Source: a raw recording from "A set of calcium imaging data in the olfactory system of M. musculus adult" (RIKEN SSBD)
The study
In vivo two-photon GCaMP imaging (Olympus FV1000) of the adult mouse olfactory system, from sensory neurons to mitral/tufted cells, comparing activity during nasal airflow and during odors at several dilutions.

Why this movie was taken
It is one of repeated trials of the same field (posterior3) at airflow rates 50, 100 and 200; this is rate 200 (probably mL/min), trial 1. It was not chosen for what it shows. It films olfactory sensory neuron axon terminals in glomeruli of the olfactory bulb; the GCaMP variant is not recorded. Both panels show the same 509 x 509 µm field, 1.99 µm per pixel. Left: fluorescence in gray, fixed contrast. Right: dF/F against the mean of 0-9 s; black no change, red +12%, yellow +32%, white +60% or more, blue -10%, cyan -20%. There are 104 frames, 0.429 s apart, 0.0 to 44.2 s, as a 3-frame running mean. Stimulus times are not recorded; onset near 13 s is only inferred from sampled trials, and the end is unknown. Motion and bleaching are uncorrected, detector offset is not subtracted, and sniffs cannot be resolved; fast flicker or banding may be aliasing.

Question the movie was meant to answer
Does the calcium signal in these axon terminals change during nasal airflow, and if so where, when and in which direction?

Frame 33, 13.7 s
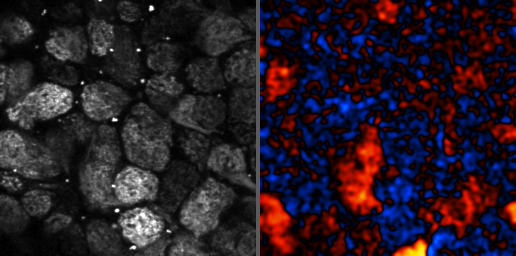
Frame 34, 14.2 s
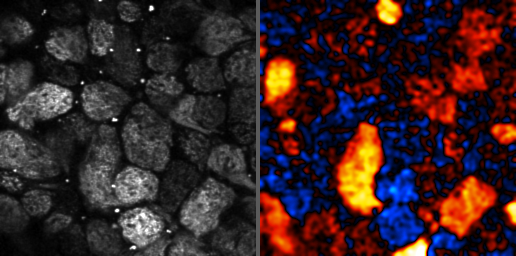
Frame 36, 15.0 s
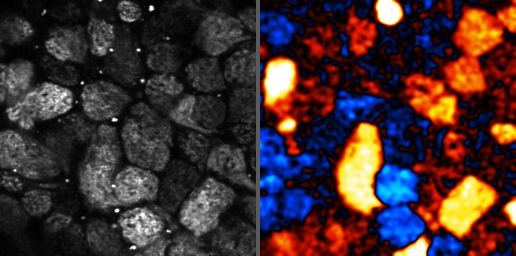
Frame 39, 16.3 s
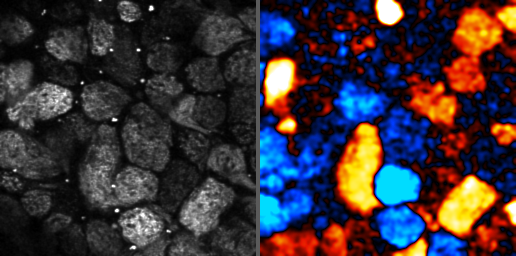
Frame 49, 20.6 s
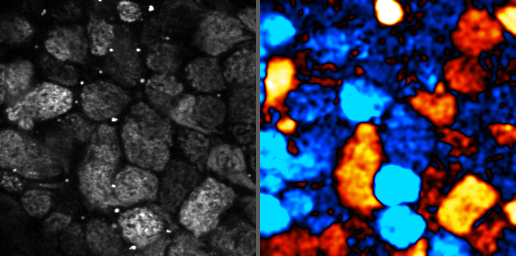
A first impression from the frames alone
Airflow pulls resting calcium in whole sensory-axon glomeruli far below baseline, and the fall deepens for about ten seconds. Seen: dF/F falls fill fixed glomerular outlines from about 14 s and grow in a graded way. The notes' raw readings put the deepest channel at about 35-38% below baseline near 23 s, and it turns upward when excitation drops. Established: adult GCaMP terminals can only dim this much if their resting fluorescence is partly calcium-bound, and presynaptic GABA-B/D2 inhibition can reduce calcium entry. Inference: these receptor channels carry substantial tonic input that airflow reduces, so flow could be encoded by loss of input as well as gain. The detector offset is not subtracted, so the true fractional fall may be larger. Turns in both directions at the same time argue against bleaching, and fixed borders argue against sideways motion.

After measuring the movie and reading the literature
Airflow dims some smell-nerve glomeruli below rest
At the presumed start of nasal airflow, the calcium signal in five whole smell-nerve glomeruli of one mouse field dropped below its resting level for about ten seconds, in all six trials opened at three flow rates; a sixth glomerulus dropped only at the fastest flow.

What could not be tested comes first: there is no zero-flow trial, drug, cell-body recording, breathing trace or calcium-insensitive label, so the cause of the dimming is open.

Sensory axons of one receptor type meet in one glomerulus, so a glomerulus that dims as a unit suggests that a whole receptor channel has lost calcium. That is seen here. About 14 s into the recording, at the presumed start of airflow, several glomeruli dim within their own outlines while neighbours brighten. The one beside the elongated glomerulus falls by 36-44%, depending on how the display's black level is treated, is lowest near 23 s and is half recovered by 29 s. The image barely moves, and the pre-flow window shows no such areas. Averaging and smoothing cannot produce opposite signs in adjacent outlines, though they may hide a brief rise before the fall.

Five glomeruli fall in six of six trials, at three flow rates. A sixth, at the lower left edge, falls in four of four trials at rate 200 and in neither of two at lower rates. All trials are of one field.

The first reader offered presynaptic inhibition as the means. If it spread from visibly excited neighbours, it should weaken when they quieten. At rate 50 sustained excitation in the field falls more than tenfold, although the early peak falls only four- to sixfold. Two of the five glomeruli dim as much or more; the other three tend to dim less at low rates, and the rate-50 baseline was already sagging. The test therefore speaks against lateral inhibition for two glomeruli and leaves it possible for three. Loss of tonic drive in the nose is my preferred explanation, at about even odds; feedback within the glomerulus also remains.

The left-edge glomerulus is the newest part. At rate 50 it rises and stays up, at 100 it stays slightly up, and at 200 it rises briefly and then falls far below rest. That rests on one glomerulus, with one trial each at 50 and 100, and it is dim and cut off by the frame. A second, reversed case was too weak to keep.

The general idea is known. The nearest paper opened, PMC6768483, reports mild suppression of dorsal-bulb responses by pressure changes; PMC13116878 reports resting glomerular activity partly driven by airflow; odour-evoked decreases are also published. The probable source, Iwata et al. 2017, could not be read. The dimming is real and a strong case of a known kind; the sign change with flow needs repeated, interleaved flow rates with a zero-flow control.

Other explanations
1. Interglomerular presynaptic inhibition (GABA-B/D2; the first reader's mechanism), about 20%. For: B, D and E tend to be weaker at low rates. Against: A and C do not follow visible excitation, and PMC7335155 says GABA-B reduction is largely intraglomerular. The distance test (-0.02 at 5-20 um, -0.09 at 40-80 um from excited pixels in 200_1) is confounded by excited edges and does not decide.
2. Intraglomerular feedback or adaptation after a brief rise, about 20%. For: F rises then falls at 200; C shows a small rise at 14.2 s (+0.04 in 200_3, +0.06 in 200_4). Against: no clear prior rise in A or B, but 0.43 s sampling with a 3-frame mean would hide a short one.
3. Ambient odour removed or added by the stream: not separable from mechanical flow; part of the main explanation.
4. Blood absorption, pH, focus or motion, 5-10%. Against: opposite signs in adjacent outlines and drift of at most 0.3 pixel. For a small share: non-target K and L also fall in 200_1 (-0.18, -0.12), and M falls at 50 (-0.08).
5. Bleaching, about 1%: signals recover.

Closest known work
Nearest opened: PMC6768483 (passages): sensory-neuron GCaMP6f in dorsal and lateral bulb, clean-air and vacuum rates varied; says the dorsal bulb 'only shows mild response suppression, particularly by intermediate changes in pressure'. Same: flow or pressure lowers sensory-input responses. Differs: regional and mild; no glomerulus falling below rest was found in the passages read. Left as new relative to it: strong, glomerulus-specific dimming below rest, and the sign change in F.
PMC13116878 (opened): stable glomerulus-specific resting calcium partly driven by spontaneous and airflow-evoked sensory firing; nostril plugging lowers it. Differs: flow removed rather than added; label not confined to sensory axons.
PMC3578271 (opened): odour-inhibited glomeruli and juxtaglomerular cells, OGB-1; attributes inhibited clusters to bulb circuitry, which counts for rival 1.
PMC7335155 (opened): sensory terminals and somata under odours at constant 100 mL/min; inhibitory responses easier to detect in glomeruli than in somata.
PMC6597857 (opened): clean-air suppression in mitral/tufted cells.
Inagaki et al. 2020, Cell Reports, on widespread inhibition in sensory neurons: title only, not opened; possibly closer.

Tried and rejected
Could processing make it? The 3-frame mean blurs onsets and may hide brief rises, but cannot create a ten-second fall. The smoothing cannot create opposite signs in adjacent outlines. Subtracting the display black enlarges fractional falls, most of all in dim F (-0.70 becomes -0.31 with black added), but not their sign. The drooping baseline exaggerates falls in 50_1.
Rejected: motion, bleaching, noise (pre-flow maps, |r| at most 0.08), global dimming as the main cause (dark pixels +0.0001 in 200_1; but -0.0009 in 50_1, about 2 SD).
Withdrawn from my first report: that low flow dims the glomeruli 'just as far' (true of A and C only), J as a sign change, and 'least excited trial has the deepest falls' as evidence, because K and L also sag in that trial.
Not used: the distance analysis and fitted recovery constants (1.3 to 82 s). Could not open PMC7443284, the Inagaki preprint or PMC8260259.

